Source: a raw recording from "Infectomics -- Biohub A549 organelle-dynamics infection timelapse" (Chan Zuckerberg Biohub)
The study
Live A549 human lung adenocarcinoma cells carrying fluorescent reporters were imaged in 3D over time on Mantis, a combined label-free and light-sheet microscope, in three conditions: uninfected, dengue virus (MOI 5) and Zika virus (MOI 5), with 81 fields per condition.

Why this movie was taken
It is one field of the dengue well (B3), recorded as part of a systematic collection and not chosen for what it shows. Left panel: fluorescence, green = CAAX-mScarlet (plasma membrane), magenta = H2B-IFP (nucleus). Right panel: label-free phase of the same field, one plane. No channel reports which cells are infected. 11 frames, 120 min apart, from 5 h to 25 h after infection (taking the archive's 'hours post perturbation' as the first frame); 0.260 µm per pixel. Fluorescence is a projection that may not span the cells' whole depth, reduced in size, shown at gamma 0.7 with fixed contrast; the brightest parts can saturate. Bleaching, drift and focus are not corrected. Fields of one well can overlap, so they are not independent replicates.

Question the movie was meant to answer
How, if at all, do the shape, membrane, nuclei and number of cells in a dengue-exposed field change over this period?

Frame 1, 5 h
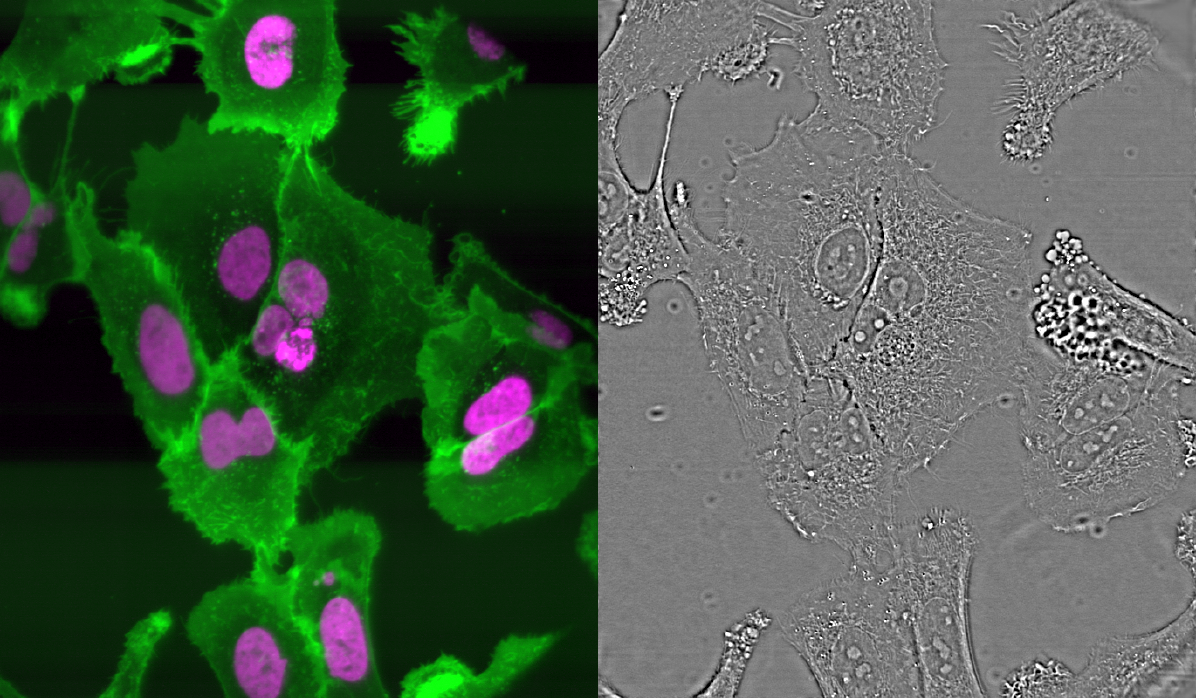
These are A549 lung carcinoma cells, spread and crawling on a sparse substrate. CAAX-mScarlet is anchored by its lipid tail in the plasma membrane, so it outlines edges, fine surface protrusions and some internal puncta that are probably endosomes. H2B-IFP sits in chromatin and reports nuclear shape and compaction. Phase adds nucleoli and granular cytoplasm.

In other work, dengue enters by endocytosis, fuses from acidified endosomes, and translates and copies its RNA on remodelled ER, with new virions typically released from roughly 12 to 24 h. At 5 h, entry and early translation would be the likely stage, but nothing here shows which cells are infected.

Most cells look viable, with broad lamellae, spiky margins, contacts with neighbours and smooth oval nuclei. Abnormalities already exist: the large central cell appears to hold two nuclei beside a compact, clumped H2B mass, perhaps an engulfed apoptotic nucleus or its own damaged chromatin. A neighbour has a bilobed nucleus, and a lower cell carries a micronucleus-like body. Two bright nuclei separated by a membrane line may be recent daughters. One cell at the right is packed with dark, high-contrast vesicles and looks stressed. A549 cells are aneuploid and divide imperfectly, so these features form a baseline and cannot be credited to dengue.

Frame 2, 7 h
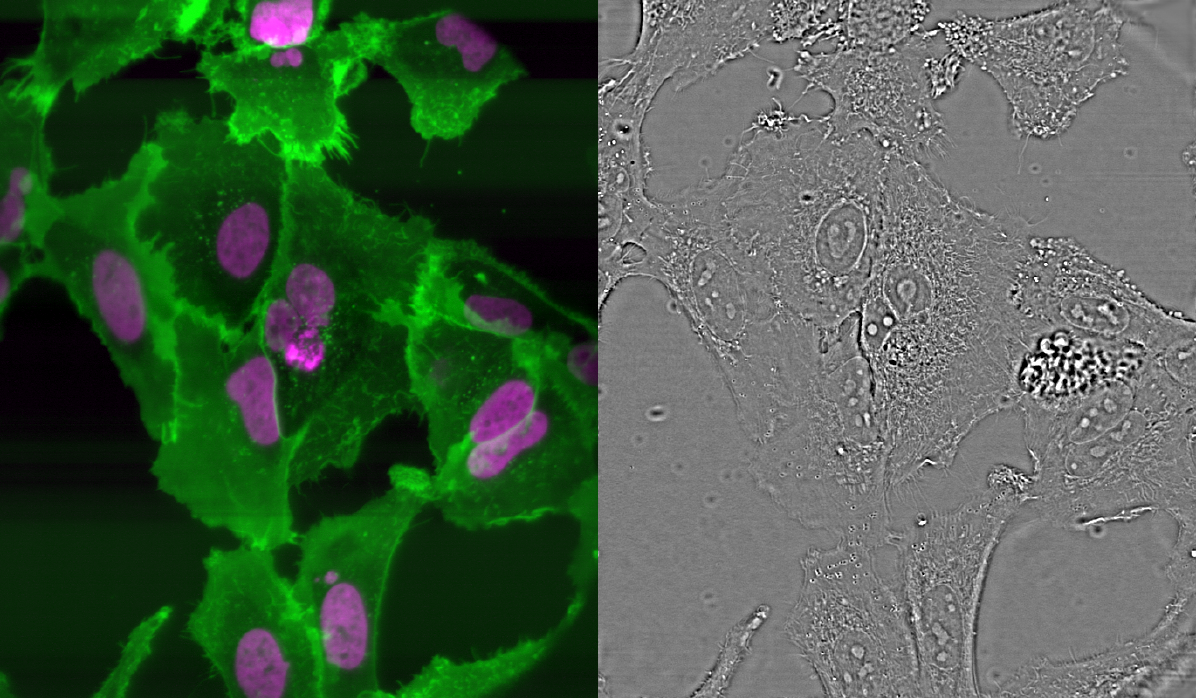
The cells spend these two hours crawling and rearranging rather than rounding up or dying. The top-right cell has re-spread its contracted, fringed end into a broad lamella, and the cell with the bilobed nucleus has moved up along the central cell. Its nucleus is now elongated with only a shallow bend, so the earlier deep notch was at least partly reversible deformation, probably from cytoskeletal forces and crowding.

The clumped H2B mass persists beside two intact nuclei, still inside a spread cell. It looks more open, but much of it saturated the detector range at 5 h, so no loosening of the chromatin can be claimed. Engulfed chromatin and damaged chromatin of the cell's own both remain possible. The micronucleus-like body also persists, and the cell at the top now shows two small H2B bodies beside its nucleus, so such chromosome-segregation errors are not confined to one cell.

One correction: the dark vesicles now form a compact body apart from a flat neighbour with a normal-looking nucleus. They may belong to a separate dying cell or remnant, rather than that neighbour.

No common change points to dengue; in other work, early replication often leaves cell shape intact.

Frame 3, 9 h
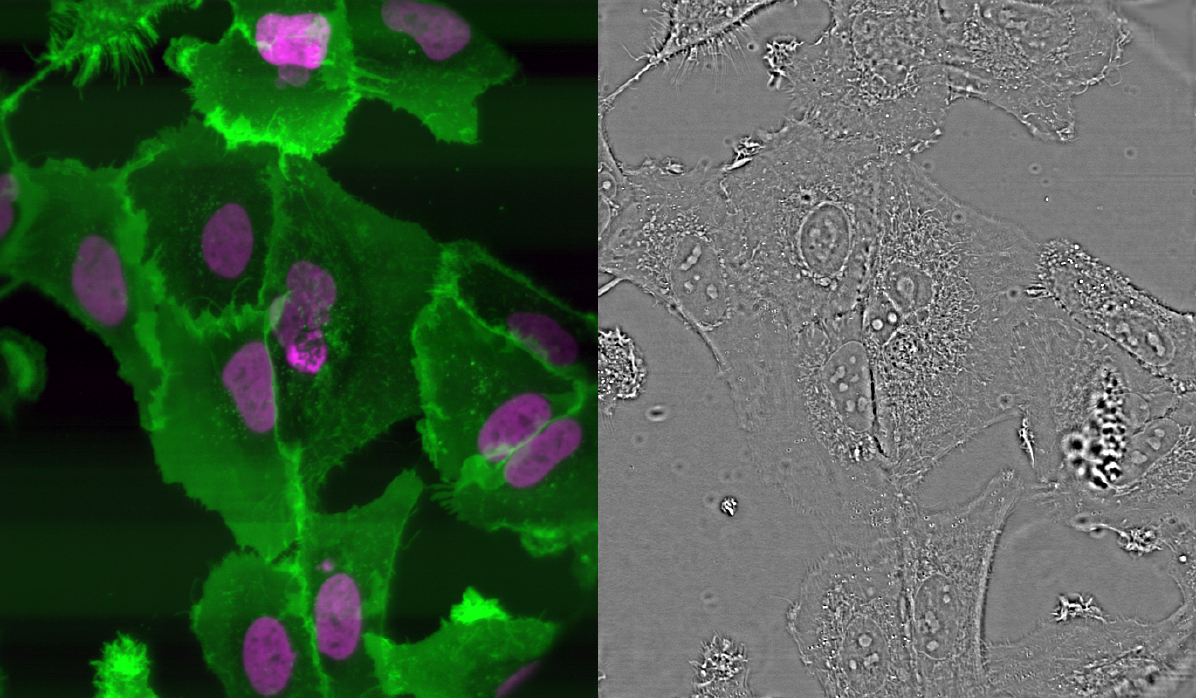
The cells are still mainly remodelling contacts and edges. The lower spread cell has lost its contact with the right-hand neighbour, which shows finger-like projections across the new gap, probably retraction fibres. The same lower cell and the large central cell now meet their left neighbours along a more continuous CAAX seam. The top cell fans out a broad lamella, while the top-left cell has pulled back to a spiky, tethered margin. Such turnover fits ordinary A549 motility.

The clumped H2B mass is resolved as a bright mesh around dark holes beside intact nuclei, now that little of it saturates. Its chromatin is about 2.4 times as bright as that in the two nuclei, so it is strongly compacted. Compaction fits either an enclosed apoptotic nucleus or damaged chromatin of the cell's own, and does not show breakdown. The paired nuclei stay smooth, with membrane between them.

The dark vesicle cluster has elongated and moved beside those nuclei. Because no H2B mass of its own accompanies it, my earlier idea of a separate dying cell is weaker; internal vesicles or an anucleate remnant fit better.

No field-wide death or nuclear change suggests a dengue effect yet.

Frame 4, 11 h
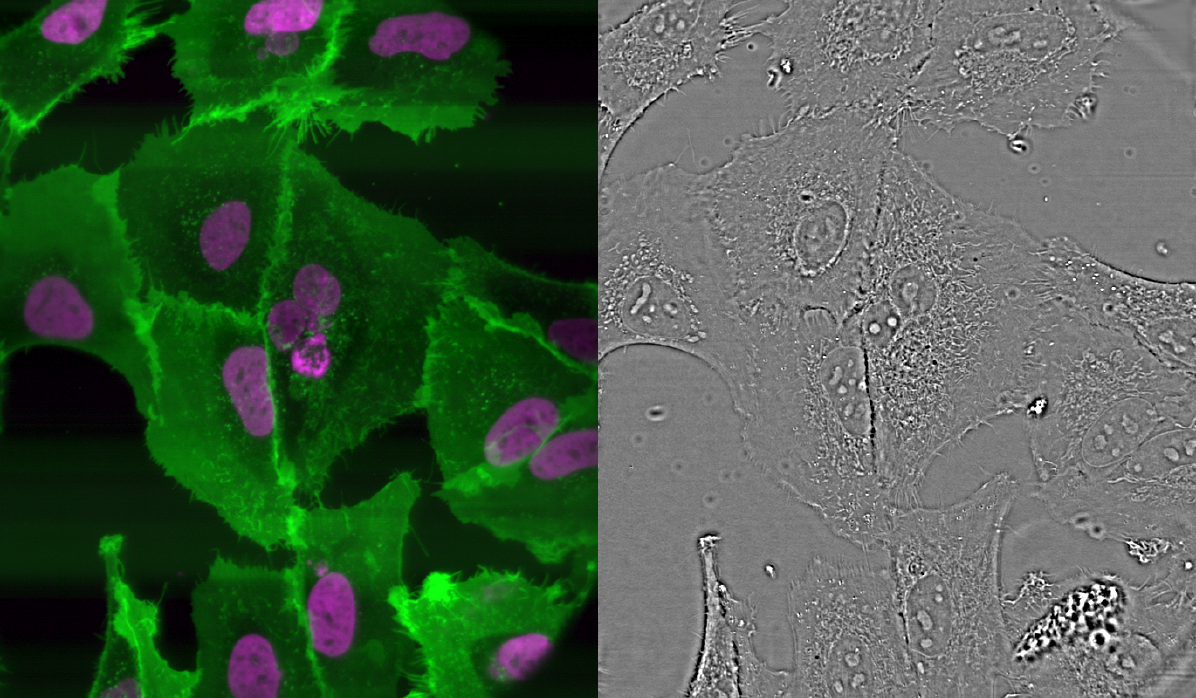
The cells keep exchanging contacts, with no death or mitosis visible. The left cell's nucleus has moved outward beside a smooth concave edge that suggests tension. The lower-left cell has lost contact with the cell above it, leaving spiky margins across the gap. At the top, several cells now meet at a CAAX-rich junction with radiating protrusions. At lower left, a spindle-shaped cell has extended a narrow process, probably the bright tuft seen earlier.

In the large central cell, the two intact nuclei have rounded and separated, so they are more clearly distinct. The clumped H2B mass remains a bright mesh beside them, about 2.4 times as bright as their chromatin, the same as at 9 h. It is therefore stable over this interval, and nothing yet shows that the cell is breaking it down.

The dark vesicle cluster now lies by the lower-right cell, leaving the paired-nuclei cells clear. This weakens my idea of internal vesicles in those cells; a mobile remnant or cell riding over neighbours fits better.

Dengue replication may be advancing unseen, but no shared change identifies it.

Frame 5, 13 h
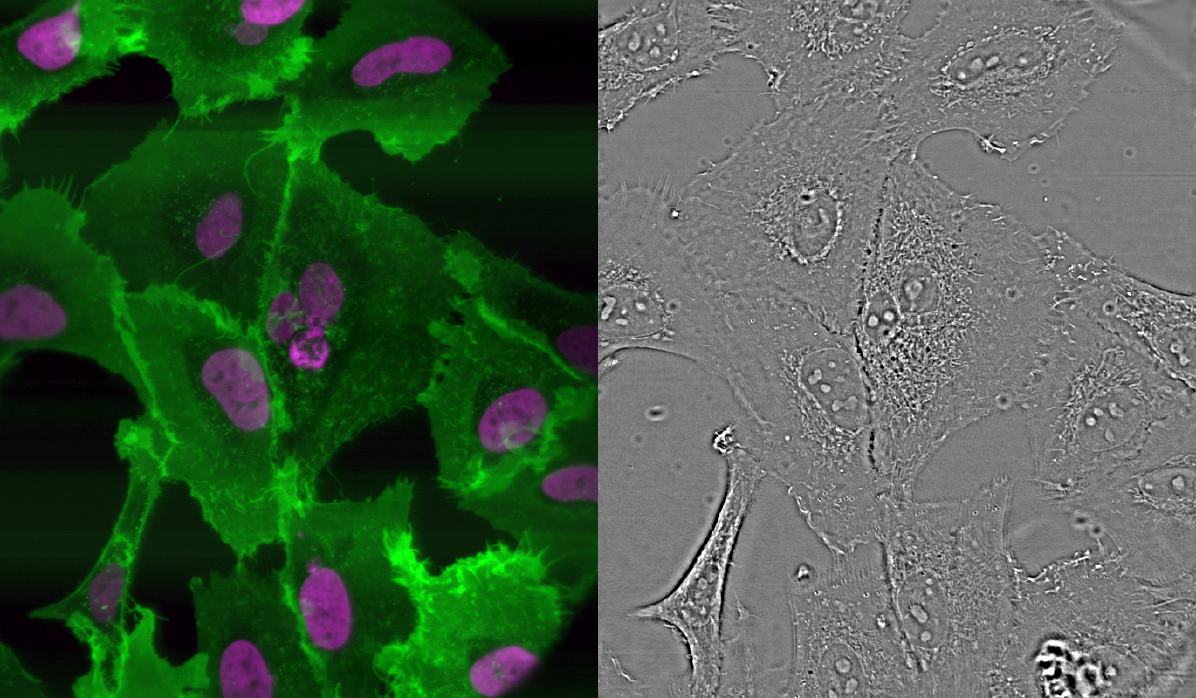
The cells are still migrating, and the clearest mover is the spindle-shaped cell at lower left. Its body has come up behind the narrow process, the nucleus now lies in the drawn-out shaft, and its tip touches the edge of the spread cell above, while the rear stays splayed, probably on adhesions not yet released. At the top, the radiating junction has partly come apart and smooth concave gaps have opened, consistent with contractile tension pulling on the remaining attachments. The paired nuclei at the right have moved well apart, supporting their being in two separate cells.

In the central cell, the clumped H2B mass is still a ring-like mesh, with a smaller ring beside it, and the adjacent nucleus is narrower and indented, perhaps by crowding. Several nuclei carry overlapping CAAX patches, probably juxtanuclear endosomes or Golgi; one was present at 11 h, so this is not evidence of dengue-remodelled ER.

No death or division is visible. Viral release could be starting by now, but these reporters would not show it.

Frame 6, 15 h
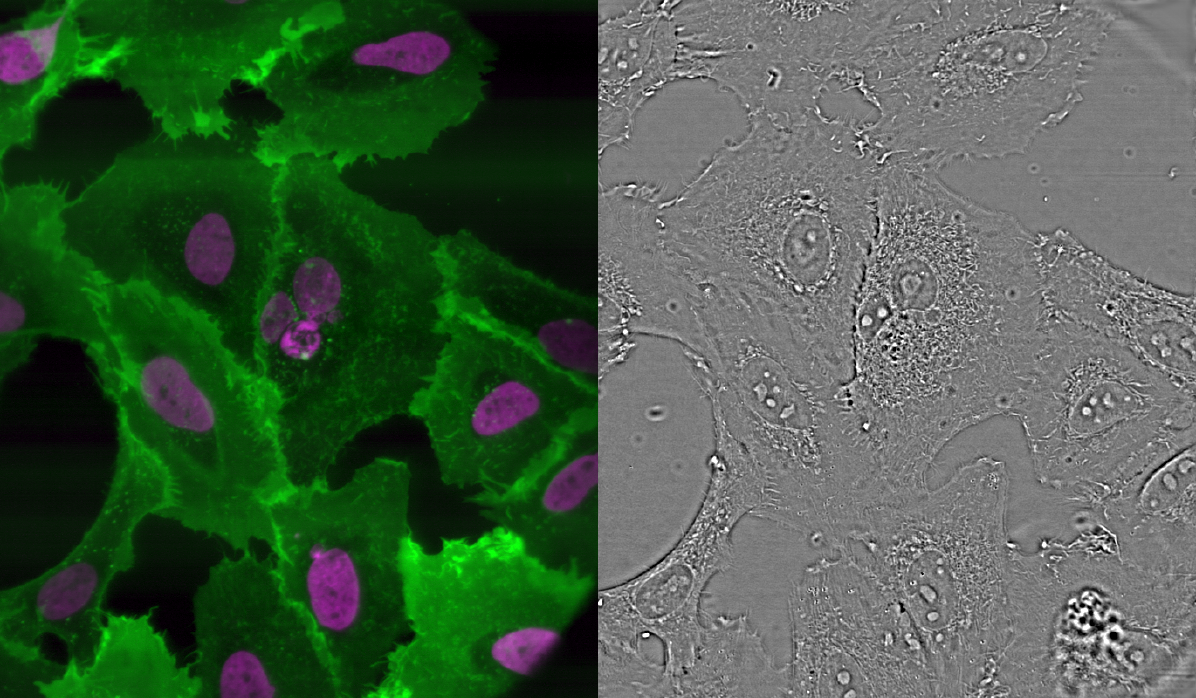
The cells are still migrating, and the spindle-shaped cell has switched from a thin shaft to a broader, spread form. Its nucleus is rounder and its former tip has widened into a spiky contact with the cell above, consistent with new adhesions relieving the squeeze on the nucleus. That neighbour has shifted away from the central cell together with its nucleus. Their sharp shared seam is now a ragged, toothed margin, probably overlapping edges or a loosening contact. The lower cell pushes a lamella into the open gap, and the top-right cell closes most of the bay beneath it.

The clumped H2B mass persists as a ring with faint fragments nearby. A CAAX spot at its rim could be endolysosomal membrane, but overlap in projection is possible. The micronucleus-like body and vesicle cluster also persist.

The CAAX patches over several nuclei have faded, so transient surface folds or overlapping neighbours now seem likelier than stable Golgi. No death, division or shared dengue effect is visible.

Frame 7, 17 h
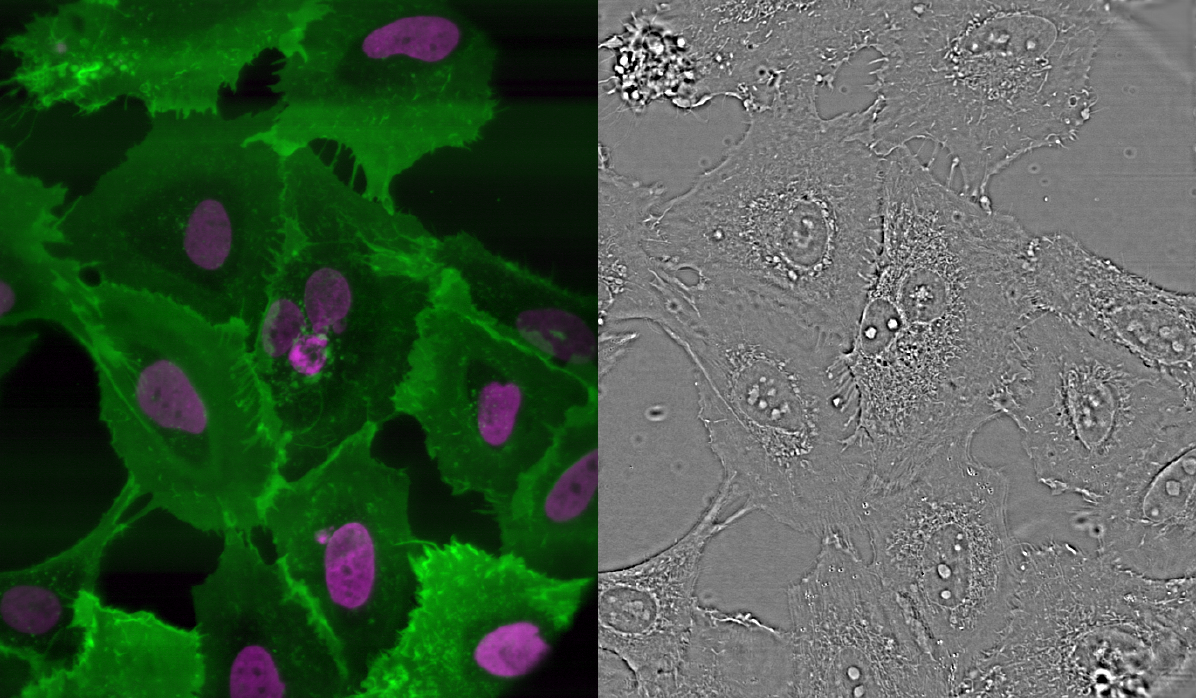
The central cell's CAAX-positive structures beside its clumped H2B mass have become larger and brighter. Small puncta have lain around this mass and the two nuclei since 5 h, so this is a change in membrane already there rather than a new gathering. Endolysosomes meeting enclosed chromatin could do this, but juxtanuclear endosomes, Golgi or overlapping folds could too. The mass still surrounds a darker centre, and both intact nuclei persist. The same cell now shows linear CAAX folds or fibres toward its upper right flank and toothed margins on its left, as if tension and neighbouring edges were reshaping it.

The top-right cell has extended a lobe down to the central cell, leaving thin strands across a small gap. The spindle-shaped cell has reversed, its broad contact now drawn out to narrow tethers, so its earlier spreading was temporary.

At top left, a vesicle-packed body with CAAX-bright clumps and only a faint H2B spot lies where a flat cell with an intact nucleus stood at 15 h. That cell may have collapsed, or it may have continued out of the field while a remnant moved in; its nucleus was already drifting toward the edge. The lower-right cluster has shifted toward the field's edge. Any link to dengue is unknown. No death was unambiguously caught, and no division.

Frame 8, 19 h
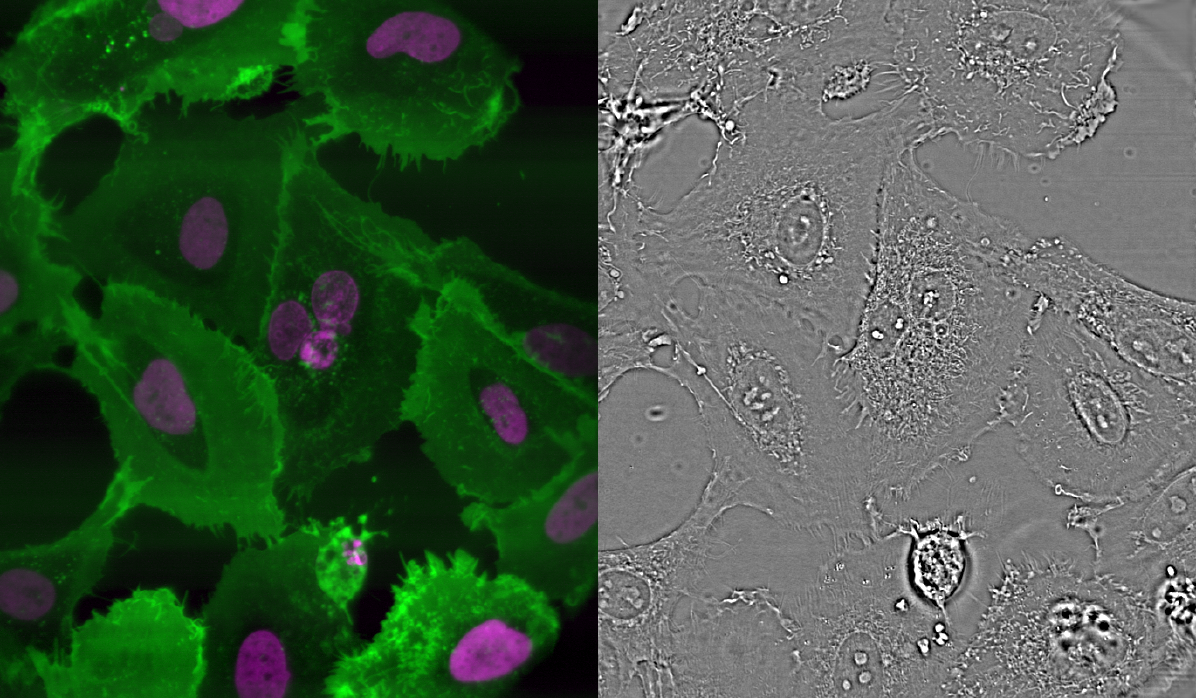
The lower spread cell, the one that carried the micronucleus-like body, has died: the first clear death in this field. At 17 h it was flat with a smooth oval nucleus. Now it is a small, dense, CAAX-bright body, with its H2B broken into compact clumps and short spikes and beads where its edge was attached. Shrinkage with nuclear fragmentation within two hours fits apoptosis, in which caspases in other cells drive contraction and chromatin cleavage.

Dengue could be responsible at this stage, but spontaneous death, genomic instability or imaging stress remain possible. The micronucleus predated the death by many hours, and what appears to be the same top cell has carried similar H2B bodies since 7 h and remains spread, so micronuclei alone do not predict death here. Neighbours keep intact nuclei, and their margins now face the vacated space without having closed it.

The central cell still holds its clumped H2B, with larger CAAX patches beside it, but this does not show that the chromatin is being processed. The top-left vesicle-packed body has become angular and spiky. Dark vesicles now overlie the lower-right cell's intact nucleus, with another cluster at the field's edge, so I may have conflated two bodies there.

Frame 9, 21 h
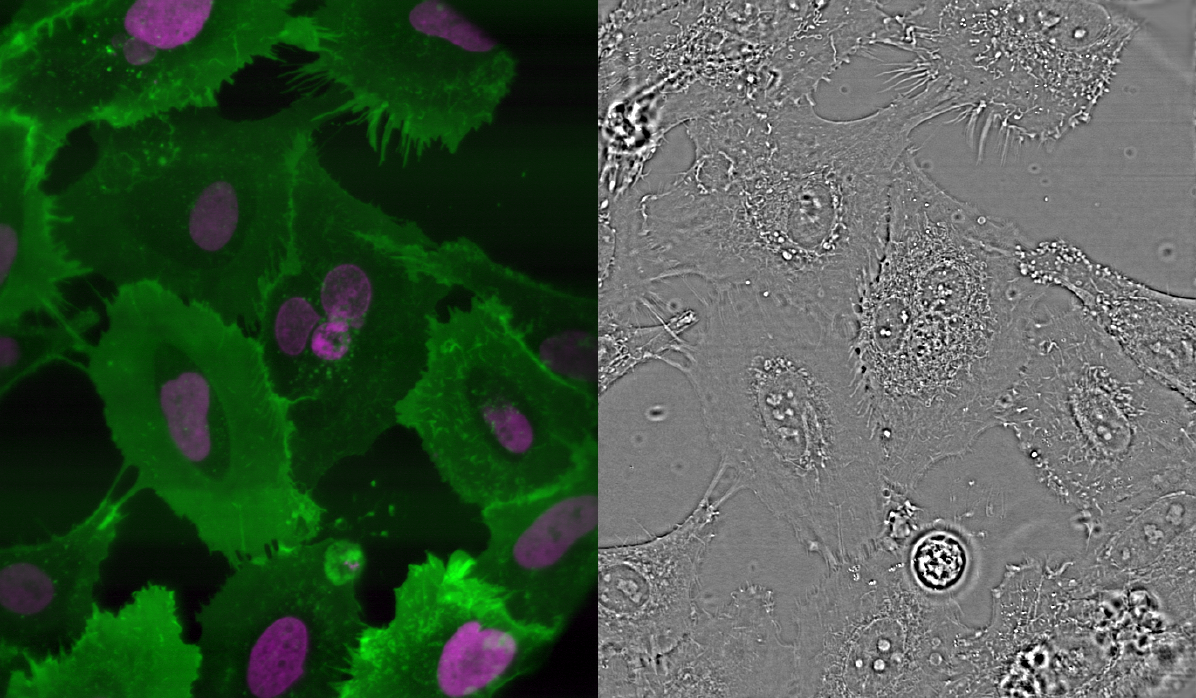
The dead cell has progressed to a detached-looking corpse. Its spiky attachments are gone and its body is now a smooth sphere, while small CAAX-positive rings and fragments remain on the vacated substrate, probably membrane left behind as adhesions tore. Its compact H2B clumps have shrunk to a small, faint remnant, consistent with continued chromatin breakdown or loss, though part may lie outside the imaged depth. The corpse rests at the margin of the lower cell; contact is visible, engulfment is not.

The left cell has spread downward beside this debris and gathered ring-like CAAX structures at that edge, perhaps ruffles or membrane fragments it is touching. Its nucleus has lengthened with a shallow notch, consistent with reshaping during movement. The top-right cell has withdrawn, leaving long retraction fibres.

The central cell's clumped H2B stays compact, still about 2.4 times as bright as the neighbouring nuclei. The large CAAX patches beside it have dispersed back into small scattered puncta, so their enlargement was transient. No second death or shared nuclear change appears, so dengue's role remains unresolved.

